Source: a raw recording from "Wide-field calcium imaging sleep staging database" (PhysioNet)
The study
A collection of wide-field GCaMP recordings from 12 mice, taken at 16.81 Hz, with each 10 s epoch scored by the authors as wake, NREM sleep, REM sleep or artefact.

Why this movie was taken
It is one recording of many in a sleep-staging collection. This minute, from mouse Ms10, was picked to hold a change of state if there was one, not for what it shows, so it may be uneventful. The authors' scores for successive 10 s epochs are REM, REM, NREM, awake, awake, NREM. The single grey panel shows the whole dorsal cortex, front apparently up, black outside the brain. Grey level reports the processed GCaMP calcium signal: mid-grey baseline, white +3.2%, black -3.2%, one contrast throughout. The whole-brain mean appears to have been removed, so shared slow waves are hidden and regions can look opposed. Single cells are not resolved. There are 504 frames over 0 to 60 s (about 0.12 s apart), each the mean of 2, enlarged 4-fold. Scale, genotype and cell type labelled are not given. No stimulus is mentioned.

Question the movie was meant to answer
How is calcium activity distributed over the dorsal cortex from moment to moment, and does its pattern differ between the scored states?

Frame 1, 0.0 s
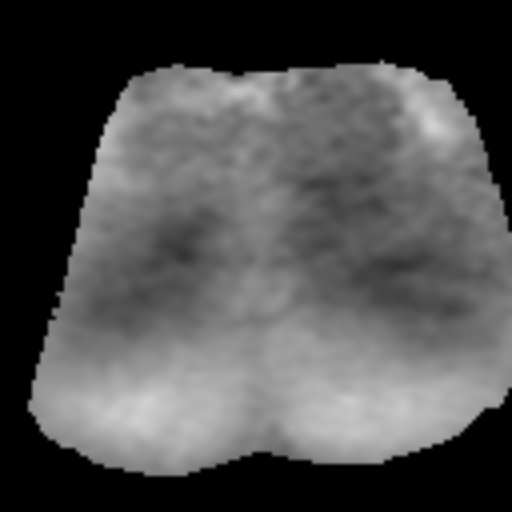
The two hemispheres of a mouse's dorsal cortex fill the field, with motor and frontal areas toward the nose, somatosensory cortex behind and lateral to them, retrosplenial cortex along the posterior midline and visual areas at the back. When neurons here fire, calcium enters and GCaMP brightens, so each point pools the activity of many cells and their processes, smoothed over tenths of a second or more by the indicator. Thalamic input, callosal fibres linking matching areas, and neuromodulators such as acetylcholine and noradrenaline shape these patterns; those modulators shift between wake, NREM and REM, and the recording asks whether the cortical map shifts too.

In this first moment, scored REM, activity is weighted toward the back: presumptive visual cortex is above baseline in both hemispheres, while a band over presumptive somatosensory cortex is below it on both sides. That mirror symmetry suggests shared thalamic or callosal drive. The front is less symmetric, with a compact active patch in anterolateral cortex of one hemisphere only. In other mouse studies, REM raises activity in posterior areas, including retrosplenial cortex, so the pattern fits, but one frame cannot establish state. Because the whole-brain mean appears removed, the low somatosensory signal means less active than the rest, not necessarily silent.

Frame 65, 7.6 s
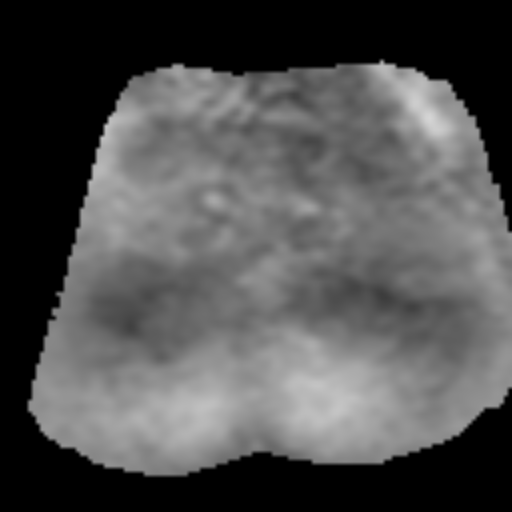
Within this REM-scored epoch, the cortex keeps its posterior-weighted pattern but slowly redistributes activity within it. Visual cortex stays above the cortical average throughout, strongest in the first 2 to 3 s. Its lateral part then fades in both hemispheres, leaving the relative high closer to the midline, probably medial visual and adjoining retrosplenial cortex. Meanwhile, the front of the low somatosensory band recovers toward baseline from about 4 s, so the least active zone now lies farther back, near the presumptive barrel-parietal border.

The drift is bilateral and takes seconds, which argues against a single travelling wave and suggests gradually changing shared thalamocortical or neuromodulatory drive. Because the mean is removed, the frontal recovery could partly reflect the posterior decline, and REM's large blood-volume changes could contribute if incompletely corrected. I should soften my earlier reading of the one-sided anterolateral patch: it barely moves or fades, so sustained local firing is uncertain, and a vascular or edge signal is plausible.

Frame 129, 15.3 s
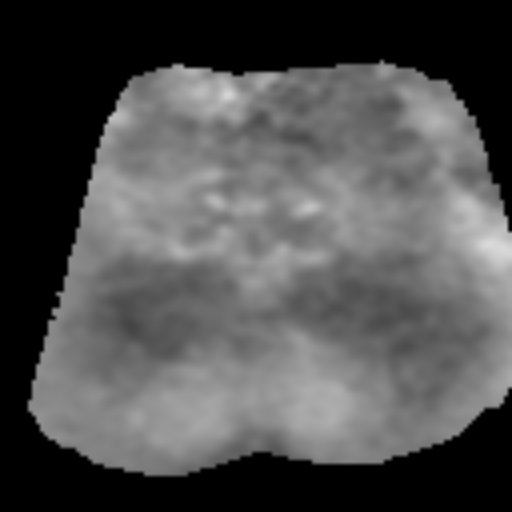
Presumptive motor and anterior somatosensory cortex gains steadily in both hemispheres, from about the cortical average to 0.3 to 0.6% above it by 14.3 s, while visual cortex eases from about 0.9% to 0.4%. The rest of the REM-scored pattern holds: visual and medial posterior areas still lead, and the presumptive parietal-barrel band stays about 0.85% below. Weakening shared drive to posterior cortex could explain the fall, but mean removal alone should lift every other area alike, and the parietal-barrel band stays flat, so the anterior gain is regional. The paired spots beside the midline brighten along with it, in fixed places with curved, vessel-like outlines. In other mice, blood volume climbs slowly through REM (PMC7758068), so incomplete correction may contribute.

By 15.3 s, lateral cortex of one hemisphere, probably face or secondary somatosensory areas, becomes clearly active without a match opposite. It had a smaller rise near 12.4 s that was gone by 14.1 s, so these look like separate local bursts; REM twitches could cause them, but behaviour is not shown. The anterolateral patch in that hemisphere has now dimmed, so my remark that it barely fades no longer holds; its source remains uncertain.

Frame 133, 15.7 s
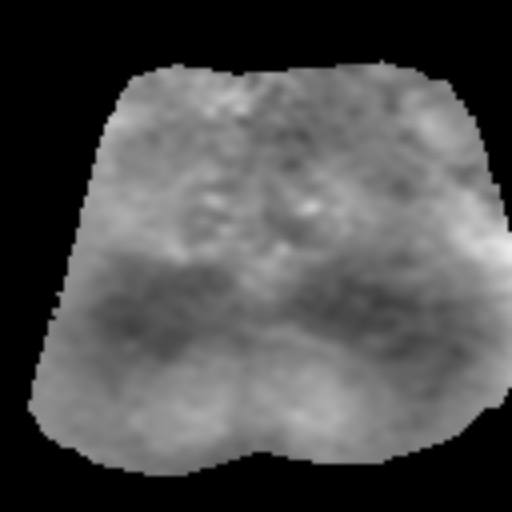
The lateral cortex of one hemisphere, probably face or secondary somatosensory areas, stays active for these 0.4 s and strengthens slightly at its outer edge, still with no equal partner opposite. Calcium left over from a single brief burst would be expected to fade, so the cells there are probably still firing or being recruited. The active zone stays in place rather than sweeping inward, which favours local or one-sided thalamic input over a travelling wave. Because it meets the edge of the imaged field, movement or blood volume remains possible.

Meanwhile, the presumptive parietal-barrel band falls a little further below the cortical average in both hemispheres, most clearly by 15.7 s, and visual cortex also slips by 0.1 to 0.2%, leaving only a slim posterior lead. Mean removal could account for part of both dips as lateral cortex rises. The fine mottling over frontal cortex changes from frame to frame and is probably noise. The map remains weakly posterior-weighted, with no sign of a state change.

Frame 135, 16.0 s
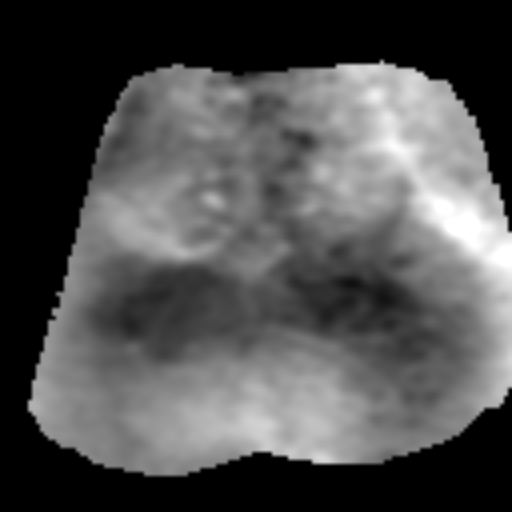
The active lateral cortex, probably face or secondary somatosensory areas, now strengthens sharply and its activity extends forward and inward into presumptive motor and frontal cortex of the same hemisphere. The lateral focus grows by 15.9 s, and the forward branch becomes distinct only at 16.0 s, so my description of activity staying in place no longer holds. Somatosensory and motor areas are strongly interconnected, so recruitment through those links, or shared thalamic input around a REM twitch, could explain this. A weaker oblique band appears at the matching site opposite, suggesting unequal bilateral drive.

The frontal branch is narrow and forked beside a dark curved line, while the opposite anterolateral edge dims, so a small brain movement over vessels may contribute; a blood-volume response alone would usually be slower. The parietal-barrel band falls further on both sides, perhaps partly through mean removal, while medial visual cortex rises slightly. This abrupt event could accompany a twitch or brief arousal, but does not establish a state change.

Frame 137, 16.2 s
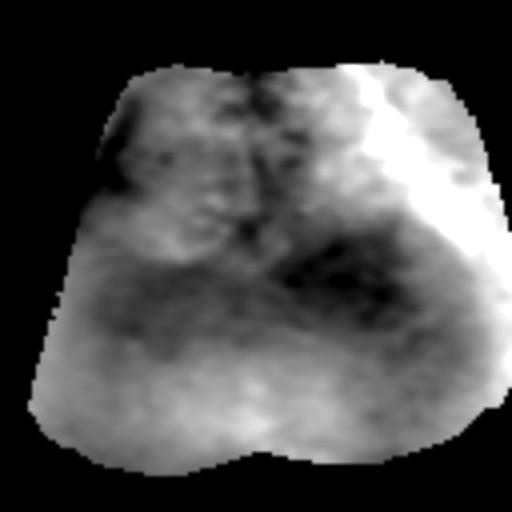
The brain or head probably moves here, perhaps with a REM twitch or brief arousal, and this now explains the forward spread better than motor recruitment, which I put first earlier. Within 0.2 s the lateral-to-frontal band widens and passes the top of the display range (+3.2%), crossing several presumptive areas with a sharp border, while the opposite anterolateral edge falls past the bottom. Opposite changes at the two edges, with dark spots deepening along the midline vessels, fit tissue and vessels shifting under the camera. Real sensorimotor firing may accompany the movement but cannot be separated from it.

The parietal-barrel zone deepens and extends forward beside the bright band, yet recovers slightly in the other hemisphere. Mean removal would lower both sides alike, so this asymmetry needs motion or unequal local activity. The weaker sensorimotor band opposite peaks at 16.1 s and then dims, whereas medial visual cortex stays above average. The underlying posterior-weighted pattern therefore persists, with no clear state change.

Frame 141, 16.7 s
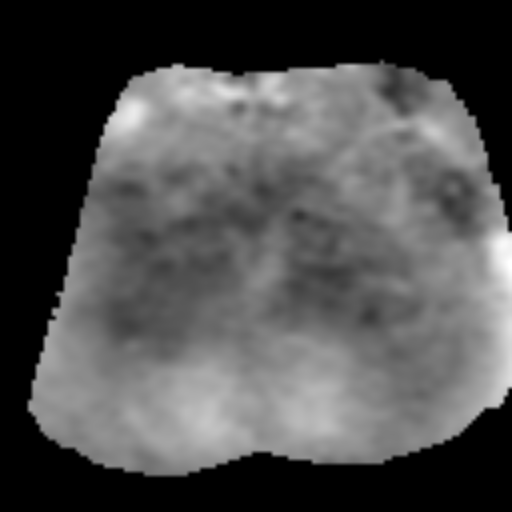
The brain probably settles back after the movement, but the cortical map it exposes is no longer the one that went in. Presumptive sensorimotor cortex, 0.2 to 0.5% above average on both sides at 15.7 s, is now 0.6 to 0.9% below, almost as low as the parietal-barrel zone behind it. A movement-linked drop in firing, blood volume or tissue still out of place could explain this. The lateral-to-frontal band stays saturated through 16.3 s, narrows by 16.4 s, collapses by 16.6 s and leaves a patch below baseline by 16.7 s. Meanwhile the opposite anterolateral edge flips from strongly low to high. Calcium clearance can be fast with some GCaMP variants, but it would not readily explain this paired reversal, so displaced tissue and vessels remain the better explanation. A small lateral edge focus persists and could be residual firing or an edge effect.

The deep low in the parietal-barrel zone beside the band lifts with it, so much of that one-sided dip was probably movement too. Visual cortex stays above average in two bilateral patches. The posterior lead therefore outlasts the disturbance, but with motion hardly over, whether the new anterior low marks a change of state is open.

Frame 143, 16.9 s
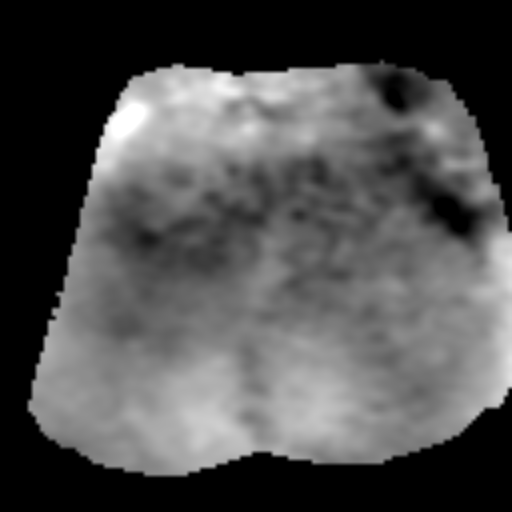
The brain probably does not simply settle back but overshoots or moves the opposite way, so my last note was too simple. The lateral-to-frontal strip that was saturated at 16.2 s now falls below the display range, darkening steadily through 16.8 s, while the opposite anterolateral edge rises strongly. This mirrors the earlier excursion with its signs reversed. Neural inhibition or falling calcium would not readily couple the two edges this way; displaced tissue would, and temporal filtering might add rebound. A delayed blood-volume rise could darken the strip, but would not easily explain the opposite edge. Fine curved streaks near the midline and a dark line between the visual areas fit shifted vessels.

The lateral edge focus dims, consistent with decaying calcium or motion. Away from the edges, the low zone moves forward: the parietal-barrel low lifts on both sides, to 0.3 to 0.7% below average, while sensorimotor cortex deepens to about 1.1% below on both sides. Visual cortex stays above average bilaterally, so the posterior lead remains, but the pattern in front of it has turned around within a second. Motion makes the cause uncertain; a brief arousal is possible, although the epoch is scored REM.

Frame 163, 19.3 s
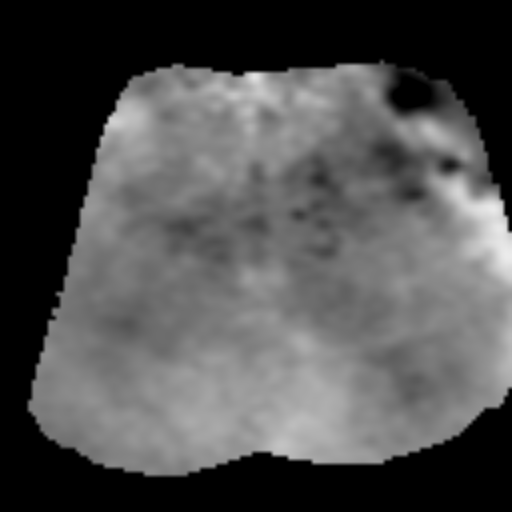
The brain probably stays displaced, or moves again, for more than a second before returning, so calling the last change a simple overshoot or filter rebound was too brief. The lateral-to-frontal low expands beyond the display range by 17.3 s, reaches the lateral edge by 17.8 s, holds through 18.5 s and breaks up by 19.0 s. A bright frontal strip crosses both hemispheres over the same period and fades with it, which favours shared tissue displacement. By 19.3 s the lateral edge is high again; local firing or further movement could cause this.

The cortical map does not return with the tissue. Sensorimotor cortex bottoms near 1.3% below average at 17.6 s and is still 0.5 to 0.7% below at 19.3 s, whereas the parietal-barrel zone, 0.9 to 1.0% below before the movement, is now only 0.2 to 0.5% below. The vessel-like spots beside the midline have turned from bright to dark. This could be an arousal that ended REM: in other mice, the large REM rise in blood volume reverses within seconds of waking (PMC7758068), and firing would shift as well. A lasting tissue offset is the alternative, and the score remains REM. Visual cortex keeps a weaker lead, continuous across the midline from 17.8 s.

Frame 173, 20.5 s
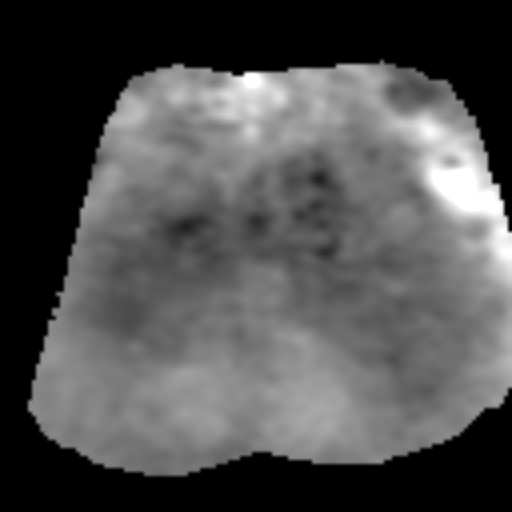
Presumptive sensorimotor and parietal cortex falls below the cortical average again on both sides between 19.9 and 20.5 s, so the recovery I noted at 19.3 s was brief. Visual cortex stays about 0.4% above average bilaterally. The scored epoch changes from REM to NREM at 20 s, yet nothing in the map changes abruptly there: the sensorimotor-low layout set up by the 16 s movement simply continues. A 10 s score does not time the transition, so REM could have ended at the movement, and mean removal would hide NREM's shared slow waves.

In one hemisphere, the anterolateral edge behaves differently: dark spots deepen at 19.6 s and fade by 19.9 s, then a neighbouring patch rises past the display range by 20.2 s and widens. Face or insular neurons could be firing, but the embedded dark spot, probably a vessel, and the very large change make local movement or blood volume at least as likely. The opposite edge shows no equal reversal, so whole-brain displacement fits less well here. The spots beside the midline that brightened earlier remain dark in the same places, strengthening a vascular contribution.

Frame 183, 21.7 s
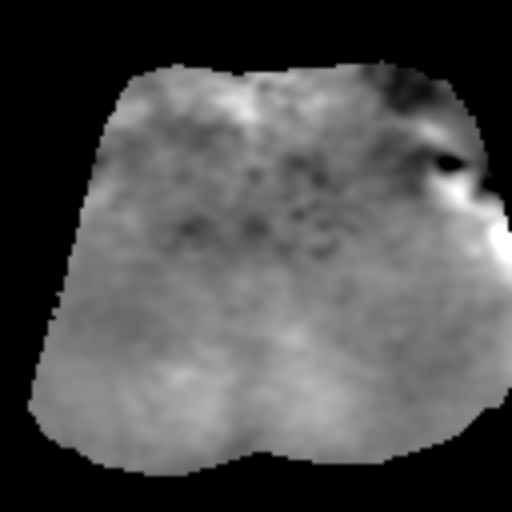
Parietal and posterior somatosensory cortex recovers toward the cortical average on both sides between about 20.9 and 21.7 s, so the fall I described at 20.5 s was another brief swing. Shared thalamocortical or neuromodulatory input could drive such bilateral changes over about a second. Mean removal alone should lift all areas alike, yet visual cortex gains only slightly. The dark spots near the midline also soften in place, consistent with a partly vascular signal.

At the anterolateral edge of the other note's hemisphere, the bright patch holds until about 20.9 s, then shrinks while its high shifts backward along the edge. The embedded dark spot deepens steadily below the display range. Decaying calcium could explain the shrinkage but not that deep low; a dilating vessel, or tissue slipping locally, fits better. The opposite edge stays quiet, arguing against whole-brain displacement. Visual cortex remains above average bilaterally, with sensorimotor cortex about 0.6% below. Without the deep parietal-barrel low, this NREM-scored layout is now clearly different from the early REM one, although the change came before the score did.

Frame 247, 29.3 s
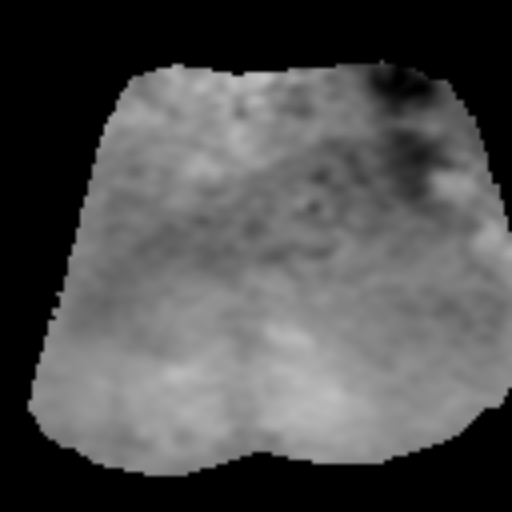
The NREM-scored cortex holds a steady layout for these 8 s: visual cortex leads by 0.6 to 0.8%, parietal-barrel cortex waxes and wanes around the average, and sensorimotor cortex stays about 0.4% below it on both sides. This is not the early REM-scored layout, in which the deep low sat farther back, over parietal-barrel cortex. Less deep parietal suppression could reflect firing spread more evenly, as reported for NREM in other mice (PMC9653484), but blood volume or a lasting tissue offset could contribute. By 29.3 s the sensorimotor low forms an oblique band that reaches farther forward in the disturbed hemisphere.

The anterolateral edge of that hemisphere probably shifts again and then relaxes slowly, so the shrinkage I described at 21.7 s was only a pause. By 23.0 s the dark spot there has spread into a broad low below the display range. By 24.2 s that low has largely cleared, and an edge strip behind it has risen past the top, fading over about 5 s to near baseline. Face or insular firing could feed this strip, but the reversal beside a vessel-like low favours displaced tissue or changing blood volume. The opposite edge also dips faintly at 23.0 s, so some wider movement is possible.

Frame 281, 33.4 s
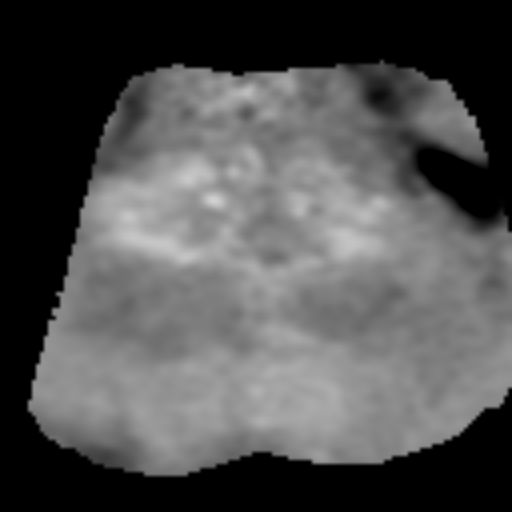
Sensorimotor cortex becomes active in both hemispheres within about 0.3 s, between 33.0 and 33.3 s, about 3 s into the epoch scored awake and the first broad break from the layout held since the 16 s movement. Until then, visual cortex led while presumptive motor and somatosensory areas stayed near or below the cortical average. By 33.4 s these areas form a bright, roughly mirror-image band about 0.8% above it, parietal cortex behind them falls and visual cortex loses its lead. Limb movement at waking could produce this through motor output, sensory feedback and thalamic drive; in other mice, facial movements during wake raise motor and somatosensory calcium (PMC9653484). Mean removal could account for part of the posterior fall.

The anterolateral edge low appears at 31.3 s, partly clears by 32.1 s, then returns larger beyond the display range at 32.5 s, about 0.6 s before the sensorimotor rise. Such reversals favour repeated tissue movement over neural silence. The opposite edge darkens at 33.3 s together with the band, suggesting wider movement at that moment. The paired spots beside the midline turn from dark to bright, so vessels may add to the sensorimotor signal.

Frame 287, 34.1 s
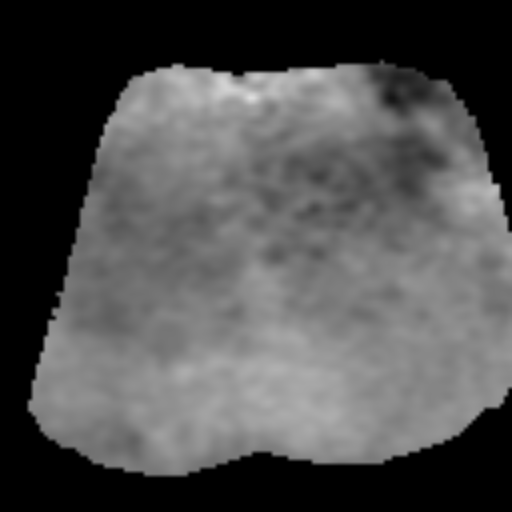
Sensorimotor cortex ends its bilateral burst, and the posterior lead returns within about half a second, with sensorimotor cortex low again. The band holds through 33.6 s, loses most of its height within the next 0.12 s, and lies below the cortical average by 33.9 s, while visual cortex regains its lead. The fastest GCaMP6 mice take about 0.14 s to lose half their signal and other lines 0.4 to 0.5 s (PMC4177405), so calcium clearing alone would be hard pressed to explain so abrupt an end. The break I described at 33.4 s was therefore a transient event of about half a second, not a lasting switch to a waking layout.

The opposite anterolateral low collapses in the same step, and the low at the disturbed edge shrinks over the next half second, so tissue probably snaps back as the burst ends. A real movement can both drive sensorimotor cortex and shift the brain; the mirror-image band still favours some neural activity, but displacement probably inflated it. The following low is mottled and vessel-like near the midline in the disturbed hemisphere, so delayed blood volume, inhibition or temporal filtering could explain it. The frontal pole brightens from 33.9 s, perhaps partly through displacement.

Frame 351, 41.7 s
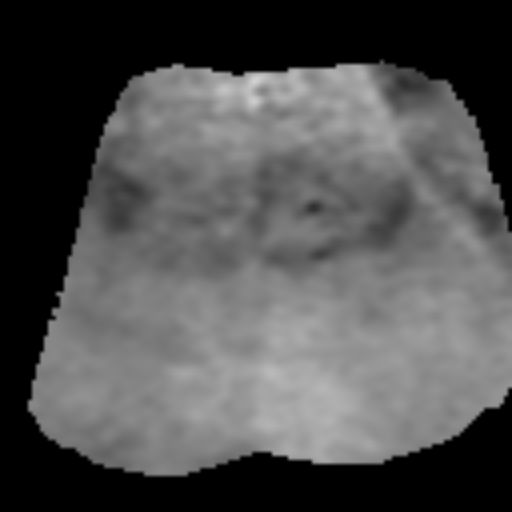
Sensorimotor cortex stays below the cortical average on both sides for the whole interval, although the mouse is scored awake throughout. The low deepens after the burst to a trough of about 1.3% at 35.8 s, a little over 2 s after the burst ended, then shallows, with a smaller dip at 40.4 s. It concentrates into a transverse band as parietal cortex behind it recovers to the average by 36.6 s. A trough at that delay, with the dark curved spots near the midline at their darkest, fits a blood-volume rise after movement, which absorbs fluorescence, better than filter rebound. A milder low was already there before the burst, however, so lower relative firing, as in quiet waking, may underlie the rest.

Visual cortex keeps its lead, though its lateral parts fade by 41.7 s. Waking has therefore not produced a lasting sensorimotor-led map here; mean removal could hide a brain-wide rise.

The anterolateral edges fluctuate separately: the less disturbed one exceeds the range at 35.4 s and is dark by 37.9 s. The straight oblique line at 41.7 s crosses area boundaries, so movement probably continues.

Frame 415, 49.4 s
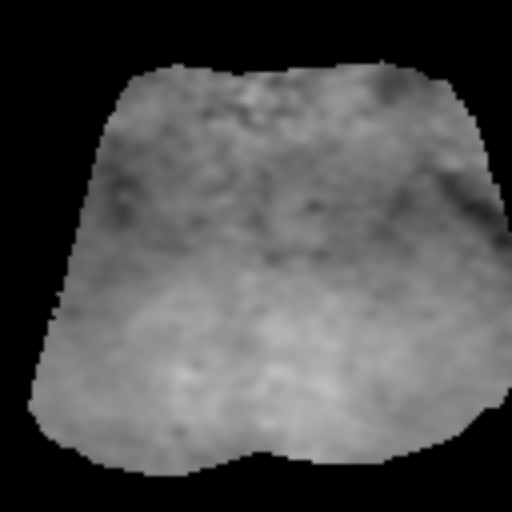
Posterior cortex widens its lead in both hemispheres late in the waking score, with presumptive parietal cortex joining the visual and medial areas. Parietal cortex first dips to about 0.5% below average near 43.5 s, then rises to 0.5% above it by 44.9 s on both sides, dips to the average near 47.3 s and is high again by 48.5 s. Shared thalamocortical drive during quiet wakefulness could pace these bilateral swings, but mean removal means the frontal high's fade after 43.1 s may exaggerate the posterior gain. The sensorimotor low eases by 44.3 s, then persists at about 0.5% below average, shallower than just after the 33 s burst. The map cannot show whether the mouse is becoming drowsy.

The dark spots near the midline nearly vanish at 44.3 s as the sensorimotor low eases, then return fainter, supporting a vascular contribution to that low.

At the more disturbed anterolateral edge, the oblique line is gone by 43.1 s. Adjacent bright and dark patches follow, then by 45.6 s an elongated low beyond the display range, which shrinks, swells abruptly again at 47.7 s and is narrow by 49.4 s. Displaced tissue explains such jumps better than neural silence; a vessel holding more blood could add a slower part.

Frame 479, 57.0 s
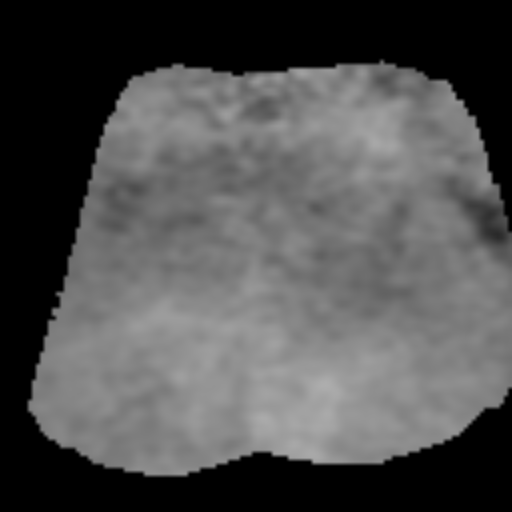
Cortical contrast weakens between 49.4 and 57.0 s, mainly after 54 s, as the score passes from wake to NREM, but the posterior-weighted layout survives. The sensorimotor low fluctuates: it eases by 51.9 s, re-forms on both sides by 53.2 s, then gives way at 54.5 s to a broad relative high, strongest in the disturbed hemisphere, and is back by 55.7 s. Brief local firing could explain this one-second swing, perhaps an NREM slow wave or a small arousal; the disturbed edge hardly moves during it, so displacement fits less well, although a dark line across frontal cortex leaves some possible. By 57.0 s parietal cortex in that hemisphere has fallen again, while its medial visual cortex keeps a slight lead. Mean removal hides any shared part of such swings.

The oblique edge low deepens abruptly near 50.9 s and has largely relaxed by 57.0 s. At 51.1 s dark lines along the midline and across frontal cortex sharpen with it, as if large surface vessels had shifted under the camera. The dark midline spots vanish at 54.5 s as sensorimotor signal rises, but are sharp at 51.9 s when surrounding cortex is nearer average, so the vascular link I drew at 49.4 s is looser than I implied.

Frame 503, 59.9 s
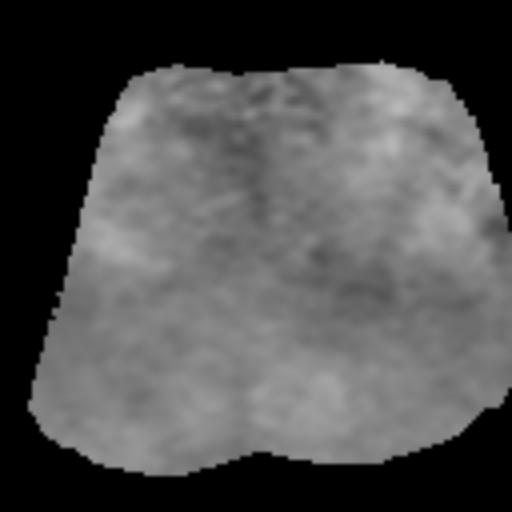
The lateral somatosensory cortex, probably face or barrel areas, gains activity in both hemispheres at the end of this NREM-scored epoch. It lies below the cortical average on both sides at 58.4 s, climbs from about 58.6 s and leaves roughly matching lateral highs at 59.9 s, while parietal cortex behind it falls, most in the disturbed hemisphere. The same pairing of lateral rise and parietal fall appeared at 54.5 s, so this may be a recurring mode of the cortex. Shared thalamic or callosal drive, perhaps an NREM slow wave, could produce it, but movement preceded it and rebound is possible. Visual cortex holds its lead until about 58.9 s and then weakens, partly perhaps through mean removal.

That movement begins at 57.2 s, when for about 0.2 s sensorimotor cortex drops to 0.7 to 0.9% below average on both sides and frontal cortex brightens. At the disturbed hemisphere's edge, the low then swells far below the display range at 57.5 s, shrinks to an oblique line by 58.0 s and breaks up by 58.9 s, so the relaxation I noted at 57.0 s was premature. Such speed favours a tissue shift over neural silence or blood volume. Across the minute, the largest lasting change of layout came at the 16 s movement, not at a scored boundary.

